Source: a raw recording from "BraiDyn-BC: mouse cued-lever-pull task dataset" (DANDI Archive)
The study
25 mice were imaged over 15 sessions while learning to pull a lever for water, to relate cortex-wide activity to movement and to changes in behaviour during learning. The same mice were also imaged at rest and, after training, under anaesthesia during sensory stimulation.

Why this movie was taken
It is one session of many (training day 10; 47 of 74 trials rewarded), not chosen for what it shows. An awake, head-fixed male VGluT1-Cre::Ai162 mouse (VG1-GC#116, 115 days old) expresses GCaMP6s in excitatory neurons; the signal is population calcium activity through the intact skull. Olfactory bulbs are at top, visual cortex at bottom, left hemisphere on the left. Left panel: blue-excited fluorescence, fixed contrast. Right panel: blue minus violet dF/F (brighter = more active; some blood-flow signal remains on vessels), against each pixel's 25th percentile in this clip, -4.0% (black) to +20.7% (white). The clip lasts 59.4 s, 199 frames, about 0.3 s each (9 raw frames averaged), so faster changes are blurred. Spatial scale not recorded. Tones (0.2 s) followed by successful right-forelimb pulls: 3.9, 27.2, 53.8 s; water: 4.3, 27.6, 54.2 s. Main lever pulls: 4.2-8.2, 8.6-9.1, 12.5-13.8, 17.4-18.0, 27.6-29.9, 30.5-33.5, 37.6-38.5, 46.3-46.9, 54.2-59.2 s, with brief ones between. No licks detected. Load-sensor body movement varies throughout.

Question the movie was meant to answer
Does activity across the dorsal cortex change around tones, lever pulls, water and body movement, and if so where and when?

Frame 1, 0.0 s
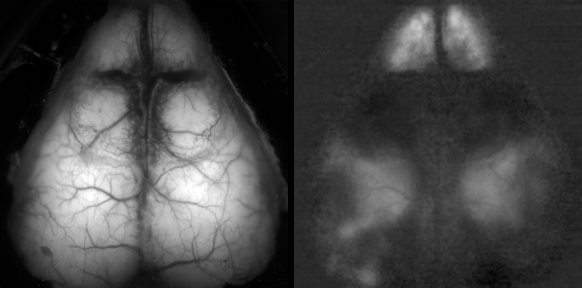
The dorsal cortex of this awake mouse is a pair of mirrored sheets of sensory, motor and association areas, joined by callosal axons and driven by thalamus and neuromodulators. GCaMP6s in VGluT1-lineage excitatory neurons, which probably include bulbar mitral and tufted cells, brightens as spiking raises calcium. Each pixel pools many cell bodies and much neuropil, and the indicator's slow decay carries activity past its cause. The task links a tone to a right-forelimb pull and then water, so auditory, forelimb sensorimotor (especially left, the crossed side) and reward-related activity could be recruited, on top of broad changes with arousal and body movement.

Before the first listed tone or main pull, the cortex is already active in a patterned way. Both olfactory bulbs are strongly elevated, perhaps from sniffing-driven input. Matched patches in the two hemispheres, probably limb and trunk somatosensory cortex reaching toward parietal cortex, are moderately raised, while frontal motor and midline cortex stay near their low baseline. Both patches send arms laterally; only the left has a clear posterior one, and a small left posterior focus, probably visual, has no clear right partner. Body movement averages only 0.4 of the session mean over these 2 s, so the patches may be the tail of movement before the clip or spontaneous activity, which is largely bilateral in mouse cortex (PMC6510533); one frame cannot separate these.

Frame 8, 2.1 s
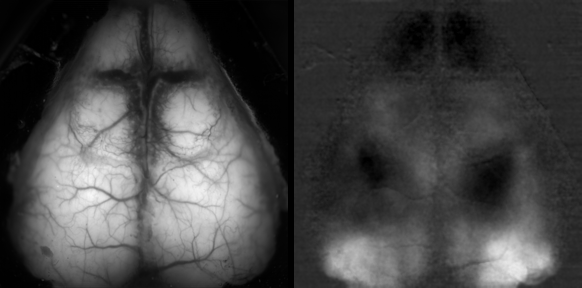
The cortex shifts from a somatosensory-dominated state to a visual one within about two seconds, before the first listed tone or main pull, so neither can be the cause. Activity in the paired limb and trunk patches holds until about 0.6 s, with the right patch briefly stronger, then collapses by 1.2 s and falls below baseline, most deeply on the right. The bulbs fade over the same period and end below baseline. A drop this quick fits neurons ceasing to fire while GCaMP6s calcium decays; the undershoot may be reduced firing, with imperfect blood-flow correction possibly contributing.

Frontal motor cortex then rises weakly on both sides from 1.5 s. Visual cortex follows: the right side starts by 1.8 s while the left is still low, and both are strongly active at 2.1 s, as midline, probably retrosplenial, cortex rises slightly. Callosal or shared thalamic drive could link the two sides. An arousal change, movement or spontaneous activity could each trigger this sequence.

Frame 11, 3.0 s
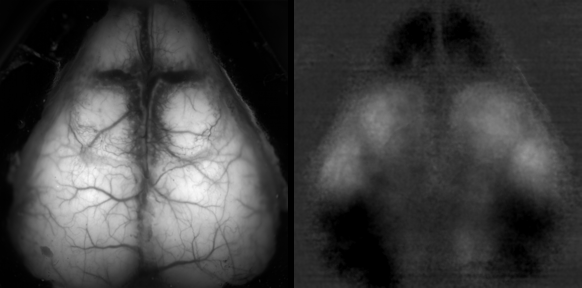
The cortex now swings from a visual state to a frontal and lateral sensorimotor one, still before the first listed tone or main pull. Excitatory activity in visual cortex fades on both sides by 2.4 s and is gone by 2.7 s. By 3.0 s a lateral posterior belt lies well below baseline, reaching farther back on the left. It takes in visual cortex and, on the left, the posterior site that answers right-whisker stimulation in this mouse under anaesthesia. Neurons there probably fire less than usual, though residual blood-flow signal could deepen the dip.

Frontal motor cortex strengthens as visual activity falls. A lateral field in front of that whisker site, probably orofacial or anterior whisker somatosensory cortex, joins faintly at 2.4 s and forms clear paired foci by 2.7 s. The limb and trunk patches meanwhile recover toward baseline and the bulbs stay low. Facial movement could recruit these areas together, as in other awake mice, while low body movement (0.6 of the session mean over 2-4 s) makes a large postural shift less likely; spontaneous activity fits too. The near symmetry argues against preparation of the right forelimb alone.

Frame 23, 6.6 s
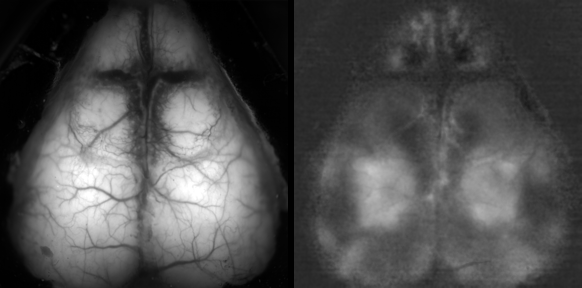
The cortex passes from a second visual burst into a sustained limb and trunk somatosensory state as the rewarded pull begins. At 3.3-3.6 s, before the tone, visual cortex is strongly active on both sides, so the earlier posterior dip was brief, while the limb and trunk patches are at or just below baseline.

The left forelimb area starts to lead at 3.9 s, in the frame between tone and listed pull, and at 4.2-4.5 s, as visual activity is gone, it is about twice as active as the right (13% against 7% at 4.5 s). That fits drive to the cortex opposite the pulling forelimb, perhaps starting with the reach. By 4.8 s frontal motor, lateral and limb areas form paired arcs, still stronger on the left, sparing medial frontal cortex. The frontal part then fades while the patches persist; by 6.6 s the trunk part is symmetric and the forelimb part keeps a left bias. Whole-body posture and limb feedback during the held pull probably sustain them, as body movement runs at twice the session mean, but water and arousal overlap in time. No distinct auditory focus follows the tone.

The bulbs recover, becoming patchy by 6.0 s, perhaps through sniffing-driven input. The midline flare at 4.2 s, fainter at 6.6 s, follows vessels while the brain image stays still, so it is probably blood-flow signal rather than firing.

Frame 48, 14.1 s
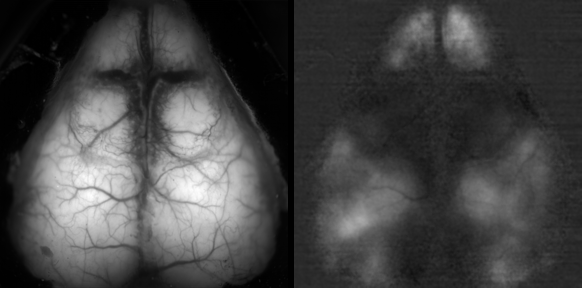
The cortex repeats its movement-linked pattern around a pull with no listed tone or water, so neither cue is needed to evoke it. During the rest of the rewarded pull, the limb and trunk patches strengthen by 7.8 s while frontal motor cortex falls low. A left strip at the posterior-lateral patch edge grows from about 7.2 s and peaks at 8.7 s, during the short second pull. Its lateral end lies where right-whisker stimulation excites cortex in this mouse under anaesthesia, so it is probably posterior whisker cortex, with trunk or parietal cortex at its inner end. By 10.2 s the patches and bulbs have largely collapsed and the strip is fading.

Paired lateral foci, probably whisker cortex, activate at 11.7 s, before the next pull; whisking or other facial movement could drive them. During that pull, at 12.9 s, limb, lateral and frontal areas are broadly active on both sides as body movement rises, arguing for whole-body feedback or arousal over right-forelimb drive alone. The vessel-bound midline flare recurs and still suggests blood-flow signal.

By 14.1 s, just after release, frontal cortex is low again, while limb patches and the left strip are weakening and the bulbs, brighter on the right, are past their 13.5-13.8 s peak. The strip was already strong during both pulls, so it is not an after-effect of movement; its joint rise with the bulbs could reflect whisking with sniffing.

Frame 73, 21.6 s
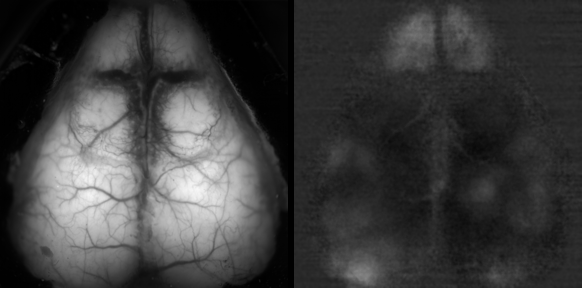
The cortex falls nearly quiet and then re-engages around another short pull with no listed tone or water, this time with a right-hemisphere bias. By 15.3 s the limb patches have collapsed and lateral cortex lies below baseline. From 16.5 s, before the pull, lateral and visual areas rise on both sides with weak frontal activity while posterior midline cortex dips. The right lateral focus outgrows the left by 16.8 s and peaks during the pull at 17.4-17.7 s. It mirrors the left site that answers right whiskers, so it is probably right whisker cortex, perhaps driven by left-sided whisking or contact.

As the pull ends at 18.0 s, frontal cortex is low and limb and lateral somatosensory areas are broadly active, still led by that right focus. Drive from the right forelimb alone would favour the left, so facial, whole-body or left-sided input is more likely. By 19.2 s activity shrinks to visual cortex and a compact right focus, probably hindlimb or trunk cortex, which persists at 20.4 s, joins a weak bilateral limb rise around a brief lever movement at 20.8 s, and weakens by 21.6 s. Body movement is low here (0.3-0.7 of the session mean), so held posture or spontaneous activity is likelier than active movement.

The bulbs peak at 18.3 s, fall below baseline by 20.4 s, then recover by 21.3 s without strong limb activity, so the two are only loosely coupled. The vessel-bound midline flare returns in this quiet period.

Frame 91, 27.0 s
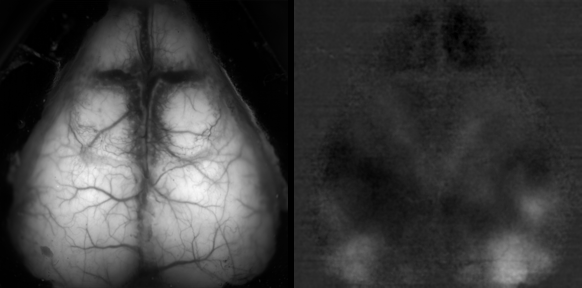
The cortex keeps cycling between somatosensory and visual states while the body is mostly still, so spontaneous activity or small movements must account for much of it. The right hindlimb or trunk focus strengthens by 23.1-23.4 s alongside a more lateral left focus, probably whisker cortex; a brief lever movement is listed at 23.4 s, but the focus was already rising. By 24.3 s the limb and parietal areas fall below baseline on both sides. The right focus rebounds at 25.2 s with weak frontal activation while lateral belts are low, then spreads into dim paired limb patches at 26.1 s. Body movement over 22-26 s is only 0.6, then 0.2, of the session mean, so this return looks more like spontaneous activity or static posture than feedback from active movement.

At 27.0 s limb activity has collapsed and visual cortex is becoming active, more on the right, with a separate right lateral focus already present at 26.7 s. That focus mirrors the left whisker site, so it is more likely whisker than auditory cortex. Frame averaging could just reach the 27.2 s tone, but GCaMP6s is probably too slow for it to be the cause. The visual burst before the first tone looked similar; expectation is possible, but two cases, amid another visual burst, cannot show it. The bulbs stay mostly low.

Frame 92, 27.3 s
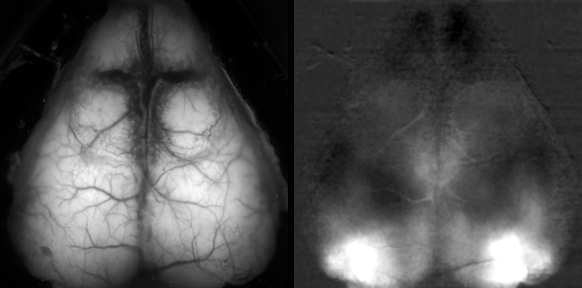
The visual burst reaches full strength on both sides and recruits midline cortex, while limb somatosensory areas stay quiet just before the listed pull and water. The left visual cortex, weaker at 27.0 s, catches up with the right within a frame, and both saturate the scale, so their true peaks cannot be compared. Shared thalamic drive or arousal, perhaps with callosal coupling, could synchronise them. Because the burst was already under way, the tone probably did not start it, although it could have added to it.

Excitatory neurons beside the midline also become active, in paired zones that are probably medial motor or cingulate cortex and retrosplenial cortex behind it. These zones spread into tissue between vessels, so they look more neural than the earlier vessel-bound flares; thin vessel and skull-edge outlines still suggest slight movement. Frontal motor cortex rises only faintly without a clear left bias, the right lateral focus merges into a visual-lateral band rather than a distinct auditory response, and the bulbs stay low.

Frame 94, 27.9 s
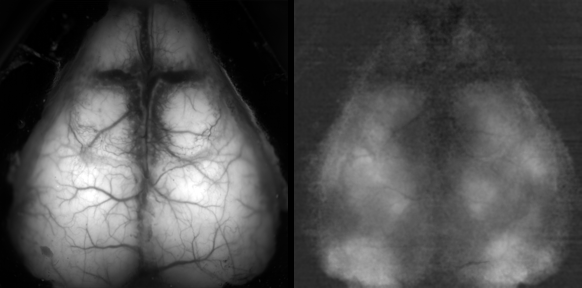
The cortex hands over from visual to sensorimotor activity as the rewarded pull begins, repeating the sequence of the first rewarded trial. Visual cortex drops to about 15% by 27.6 s and 10% by 27.9 s, as expected if its neurons fire less while GCaMP6s calcium decays. Frontal motor and limb areas rise together on both sides at 27.6 s, within a general lift of the whole cortex, and the left forelimb area already leads the right. By 27.9 s limb and lateral somatosensory areas form paired arcs that spare the midline.

The left forelimb area is about 1.6 times as active as the right at 27.9 s, consistent with input from the pulling right forelimb, but a compact right hindlimb or trunk focus and right lateral activity point to whole-body and perhaps facial movement too. Water arrives with the pull, so reward cannot be separated.

The midline flare at 27.6 s follows vessels, as at 4.2 s, and vanishes by 27.9 s, suggesting blood-flow signal, with slight movement possible. The bulbs recover toward baseline.

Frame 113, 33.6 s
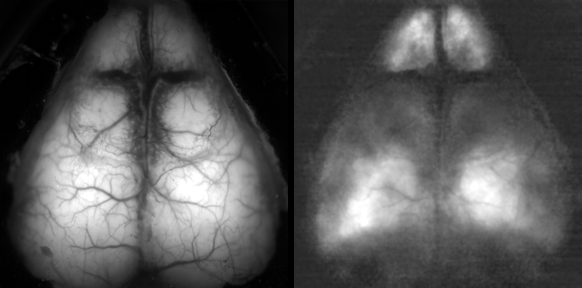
The cortex settles into a long limb and trunk somatosensory state that builds across two pulls, as it did during the first rewarded pull, while body movement stays at 1.7-2.0 times the session mean. Visual activity is gone by 28.8 s and stays low, while the paired patches persist through the release near 30 s and are strongest at 32.7-33.6 s. Continuing firing must sustain them, since GCaMP6s decay alone would make them fade. Until 31.8 s a compact right focus, probably hindlimb or trunk, outshines its left partner, while during the second pull the forelimb area in front of it is stronger on the left. The pulling limb and hindlimb, trunk or bracing feedback therefore probably both contribute.

Lateral foci, probably whisker or orofacial, accompany the pulls throughout. Frontal motor cortex strengthens modestly at 32.7-33.0 s, then drops by 33.6 s, just after release. The left posterior-lateral strip intensifies from 33.3 s, before release, and is strong at 33.6 s, as in the first rewarded trial.

The bulbs brighten by 30.3 s, dim with posterior zones below baseline at 31.5-31.8 s, and rebound by 33.6 s while the patches stay active. Sniffing bouts could explain this. The vessel-bound midline flare at 29.7-30.3 s again suggests blood-flow signal.

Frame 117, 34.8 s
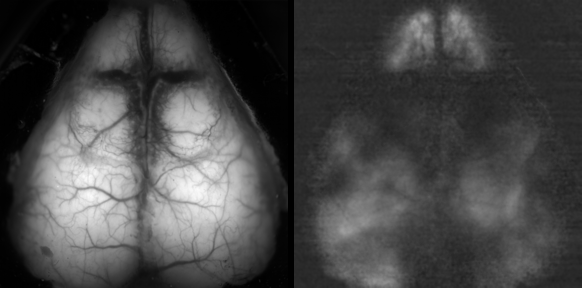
The sustained limb and trunk somatosensory state breaks down within about a second of lever release (33.5 s; only a brief lever movement follows at 33.8 s), probably because posture and limb feedback stop driving these neurons, as body movement falls to 0.6 of the session mean over 34-36 s. The paired patches begin to dim at 33.9 s and are faint by 34.8 s, a fall quick enough that firing must have dropped sharply, with GCaMP6s decay setting much of the remaining slope. Frontal motor cortex sinks to about baseline.

The left posterior-lateral strip behaves differently: it peaks at 33.9 s, stays strong at 34.2 s while the limb patches fade, and only then declines. It therefore probably has its own input outlasting the pull, most likely from the right whiskers, since its lateral end matches this mouse's right-whisker site. The bulbs also peak at 33.9-34.2 s and drop by 34.5 s, which fits a whisking and sniffing bout ending.

As the limb areas quieten, visual cortex rises modestly from 34.2 s, more compactly on the left, and weak lateral, probably whisker or orofacial, foci remain. This again resembles a somatosensory-to-visual handover, so far incomplete and without any listed cue.

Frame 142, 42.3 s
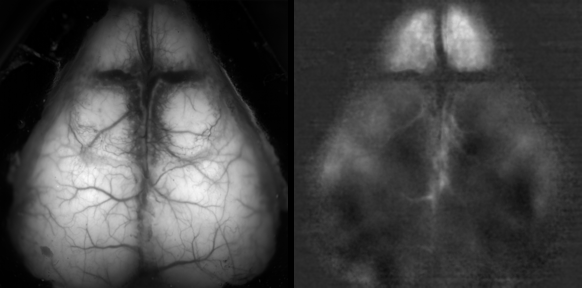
The cortex runs through another movement cycle around a short pull with no listed tone or water, then fires a full visual burst. Limb activity is gone by 36.0 s, leaving a left lateral focus, so the earlier visual handover did not develop. By 37.2 s, before the listed pull onset, compact foci fire on both sides, slightly stronger on the left, in probable whisker cortex. Whisking or facial contact could drive them, and their near symmetry argues against right-forelimb preparation alone. Around the pull, limb, trunk and posterior-lateral areas fill in and the bulbs brighten, peaking near 38.4 s as frontal cortex goes low. By 39.9 s most areas are quiet.

At 40.2 s visual cortex jumps within one frame from near baseline to about 13% on both sides, holds at 40.5 s, and halves by 40.8 s, while limb areas sink and medial zones rise. No tone is near and the only listed lever movement, a brief one at 40.6 s, comes after its start. Shared thalamic or arousal input, or an eye movement, could synchronise it; saccades drive mouse visual cortex (PMC9534749).

The bulbs then climb to about 12%, and by 42.3 s, with another brief lever movement, weak frontal-lateral arcs strengthen over a posterior-lateral dip, resembling 3.0 s. The vessel-bound midline flare at 41.1 and 42.3 s still suggests blood flow; because the bulbs brightened without it at 38.4 s, it cannot explain all bulb activity.

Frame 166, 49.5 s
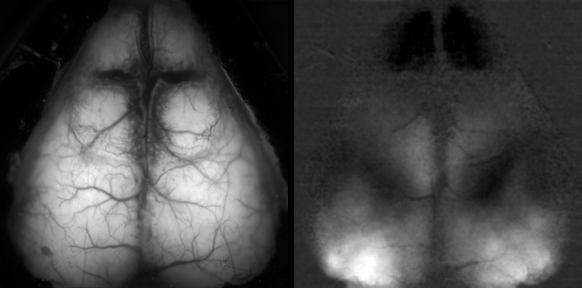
The cortex runs another full cycle around a short pull with no listed tone or water, ending in a visual burst. Limb and posterior-lateral areas sink below baseline by 43.5 s, and the cortex and bulbs are quiet by 44.7 s. At 45.9 s, before the listed pull onset, frontal motor cortex rises modestly on both sides with a stronger right lateral focus, probably whisker cortex. That is the wrong side for right-forelimb drive alone, so facial or postural movement probably contributes. Just after release, at 47.1 s, limb and lateral somatosensory areas are active on both sides and the bulbs brighten, as at 38.4 s; sniffing could explain the latter.

By 48.3 s only faint limb foci remain and visual cortex is below baseline. Visual cortex starts to rise at 49.2 s and fires strongly on both sides at 49.5 s, in the stillest two seconds of the clip so far (0.1 of mean body movement), so gross movement is an unlikely trigger. The bulbs, already low from 48.9 s, reach their deepest point, so their fall precedes the burst. Paired medial zones join with dark vessels, supporting the neural reading at 27.3 s over a vessel flare. Like the 40.2 s burst, this one has no tone near it, weakening the link to expectation.

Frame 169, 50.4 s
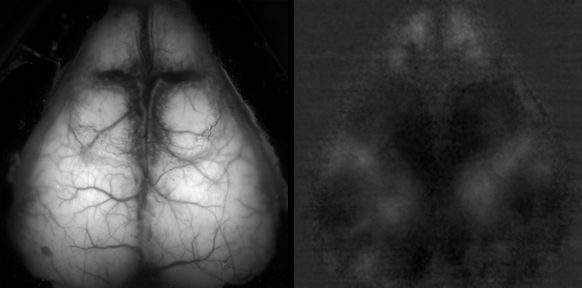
The cortex leaves the visual burst and returns to a weak somatosensory state within about a second, with no listed tone or main pull. A brief lever movement is listed at 49.7 s, just as the handover begins, and body movement rises from 0.1 to 1.1 of the session mean between 48-50 and 50-52 s, so a small movement could have helped to trigger it. Visual cortex fades to about 60% of its peak by 49.8 s and 20% by 50.1 s, and is near baseline by 50.4 s. Its neurons must have largely stopped firing; a drop this fast for GCaMP6s may also include residual blood-flow signal.

Limb and trunk areas, near baseline during the burst with a deeper dip in right lateral cortex, climb by 49.8 s and form weak paired patches by 50.1 s: two foci on the left, a band reaching laterally on the right. They are already weakening at 50.4 s while surrounding cortex sinks further. Postural or whisker feedback could briefly drive them.

The medial zones fade more slowly, then drop with frontal cortex below baseline. Vessels there flip from dark to bright at 49.8 s, so blood flow or slight movement contaminates them despite a probable neural component. The bulbs rebound from deep suppression to modest activity, perhaps as sniffing resumes.

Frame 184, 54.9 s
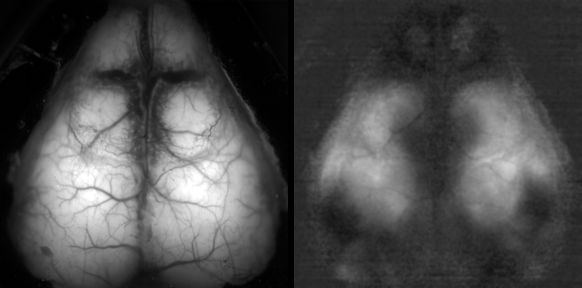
The cortex passes through near-silence and two visual bursts before entering a sensorimotor state with the third rewarded pull. By 51.0 s the weak limb patches have collapsed and most areas lie below baseline, while the bulbs brighten. At 51.9 s visual cortex fires strongly on both sides with medial, probably retrosplenial, zones, is nearly off by 52.2 s and below baseline by 52.5 s. A second, stronger burst follows at 52.8-53.1 s (about 13%), over deeply suppressed limb areas. The bulbs sit below baseline in both bursts and recover briefly between them; pauses in sniffing could explain this pairing.

The second burst is already fading by 53.4 s, with faint frontal activation, so the 53.8 s tone did not begin the handover. All three tones come within a second of a visual burst, but bursts at other times keep any link to expectation weak.

Frontal motor cortex strengthens at 54.0 s, around pull onset, before limb areas recover. By 54.9 s frontal, limb and lateral areas form nearly symmetric arcs, so whole-body feedback or arousal probably adds to right-forelimb drive; water overlaps. The vessel-bound midline flare recurs at 54.0 s, as at both earlier rewarded pull onsets, while the brain image stays still, favouring blood flow.

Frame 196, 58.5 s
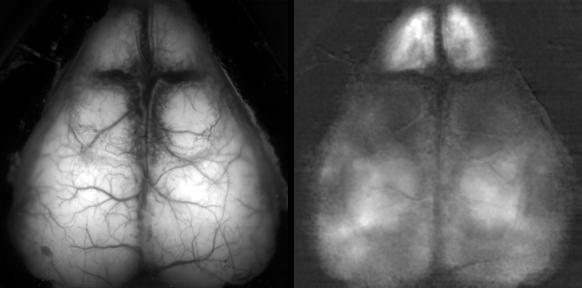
The cortex settles into a sustained limb and trunk somatosensory state during the held pull, as in the first two rewarded trials, so this is the most repeatable task-period pattern here. Frontal motor activity fades by 55.5-56.1 s, while the paired patches persist and strengthen at 56.7 s. Bilateral posture and limb feedback probably sustain them, as body movement climbs to 1.8 and then 2.3 times the session mean, although water and arousal overlap.

The bulbs swing from well below baseline at 55.2 s to intense activity by 58.5 s, perhaps as sniffing strengthens. The left posterior-lateral strip emerges at 57.0-57.3 s and is strong at 58.5 s, before the listed release at 59.2 s, as in the first trial, where it also grew during the held pull.

Visual cortex, suppressed until about 57.0 s, rises moderately on both sides by 58.5 s alongside active limb areas and bulbs. These states therefore can overlap; broad arousal could explain it, with residual blood-flow signal contributing. The midline flare of 56.7-57.3 s turns dark at 57.9 s along vessels without a matching image shift, again favouring blood flow.

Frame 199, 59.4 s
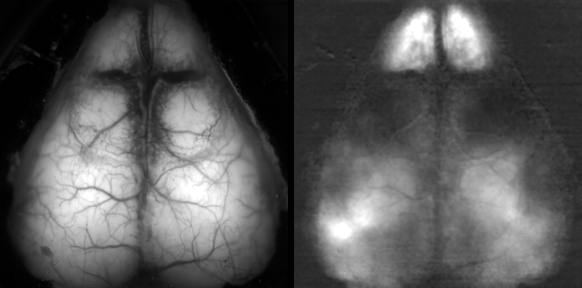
Activity concentrates in the left posterior-lateral strip as the held pull ends, while the bulbs stay intensely active. The strip resolves into two foci by 58.8 s. Both intensify to 59.1 s, before release at 59.2 s, so feedback from release cannot have started the rise. By 59.4 s both are still at the top of the scale, the inner one just beginning to dim. The lateral focus lies where right-whisker stimulation excites cortex in this mouse under anaesthesia, so right-whisker input is the likeliest drive; the inner one is probably neighbouring whisker, trunk or parietal cortex. The right side shows only a broader, weaker posterior-lateral field, so broad arousal alone cannot explain the strip. Rodents often coordinate whisking with sniffing (PMC4887653), so the joint bulb activity fits, but neither behaviour is seen.

The limb patches peak near 58.8 s and ease only slightly, while frontal cortex sinks and visual cortex stays moderately active.

Across the clip, rewarded pulls repeatedly bring frontal then sustained bilateral limb activity. Similar patterns occur without a listed tone or water, and limb activity rises and falls with measured body movement (correlation about 0.8 over 2-s steps), pointing more to body movement and state than to cues; no distinct tone or water response is separable.

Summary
In awake cortex, thalamic, callosal and neuromodulatory inputs shape excitatory firing across linked areas, reported by GCaMP6s as pooled, slowly decaying calcium signals. Here the cortex cycled among largely bilateral states. Limb and trunk somatosensory cortex was active at 0.0 s and collapsed by 1.2 s. Visual cortex burst at 2.1, 3.3, 27.3, 40.2, 49.5, 51.9 and 53.1 s, each time with limb areas near or below baseline. Around the three rewarded pulls, visual activity gave way to frontal motor and lateral sensorimotor activity (4.2-4.8, 27.6-27.9, 54.0-54.9 s), then to sustained limb and trunk activity with lower frontal activity (6.6-7.8, 32.7-33.6, 56.7-59.1 s), probably maintained by posture and limb feedback. The second sustained state spanned two pulls and broke down by 34.8 s. Shorter pulls with no listed tone or water recruited overlapping areas (12.9, 18.0, 38.4, 47.1 s). The bulbs swung from deep suppression (49.5, 55.2 s) to intense activity (58.5-59.4 s), perhaps with changes in sniffing.

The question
Yes for movement, not separably for tone or water. Activity changes clearly around pulls: frontal-lateral near rewarded onsets (4.8, 27.9, 54.9 s), then bilateral limb and trunk (6.6, 32.7-33.6, 56.7-58.5 s). Left forelimb bias, expected for the right forelimb, is about twofold at 4.2-4.5 s, 1.6-fold at 27.9 s and nearly absent at 54.9 s, so whole-body movement or arousal probably contributes. Body movement, averaged over 2-s steps, tracks limb (correlation about 0.8) and lateral somatosensory (0.75) activity best, frontal cortex (0.6) and the bulbs (0.4) less, and visual cortex hardly (0.2); in another session of this mouse (day 13) limb areas again followed it (0.7) and visual cortex did not. Some uncued patterns (18.6-25.2 s) occur while the body is nearly still, so movement is not the only source. Visual bursts before tones began without them and others had no tone near. No distinct auditory response follows, but white noise gave no isolated auditory focus in this mouse under anaesthesia either, so that absence is weak evidence. Water coincides with pulling, so reward is inseparable. Three rewarded trials, frame averaging and residual blood-flow signal limit timing and cause.

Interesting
1. Visual cortex fires brief bilateral bursts (seven, rising in one or two frames) while limb cortex is quiet, often sinking (40.2, 51.9, 53.1 s). This could reflect quiet-state thalamic events, small arousals, or eye movements, since saccades drive mouse visual cortex (PMC9534749). Fairly sure of the pattern, which recurs on day 13, not its cause; both areas rise at 58.8 s. Track eye and pupil, and repeat in darkness.

2. A left posterior-lateral strip recurs (8.7, 13.5, 33.9-34.2, 58.5-59.4 s), outlasting limb activity at 34.2 s and preceding release at 59.1 s. Its lateral end matches the site excited by right-whisker stimulation in this mouse, so right whiskers are the likeliest drive. Sure of the asymmetry here, but on day 13 the two sides were about equal, so it is not a fixed bias. Film both whisker pads and trim right whiskers.

3. The bulbs are near or below baseline at all seven visual bursts, their dips sometimes starting first (1.5, 48.9 s), and often brighten with somatosensory activity (38.4, 47.1, 58.5 s). Breathing could be coupled to cortical state. Low confidence: overall the bulbs and visual cortex are uncorrelated, several day 13 bursts came with raised bulbs, and blood flow may contribute. Record nasal airflow alongside calcium-insensitive fluorescence.

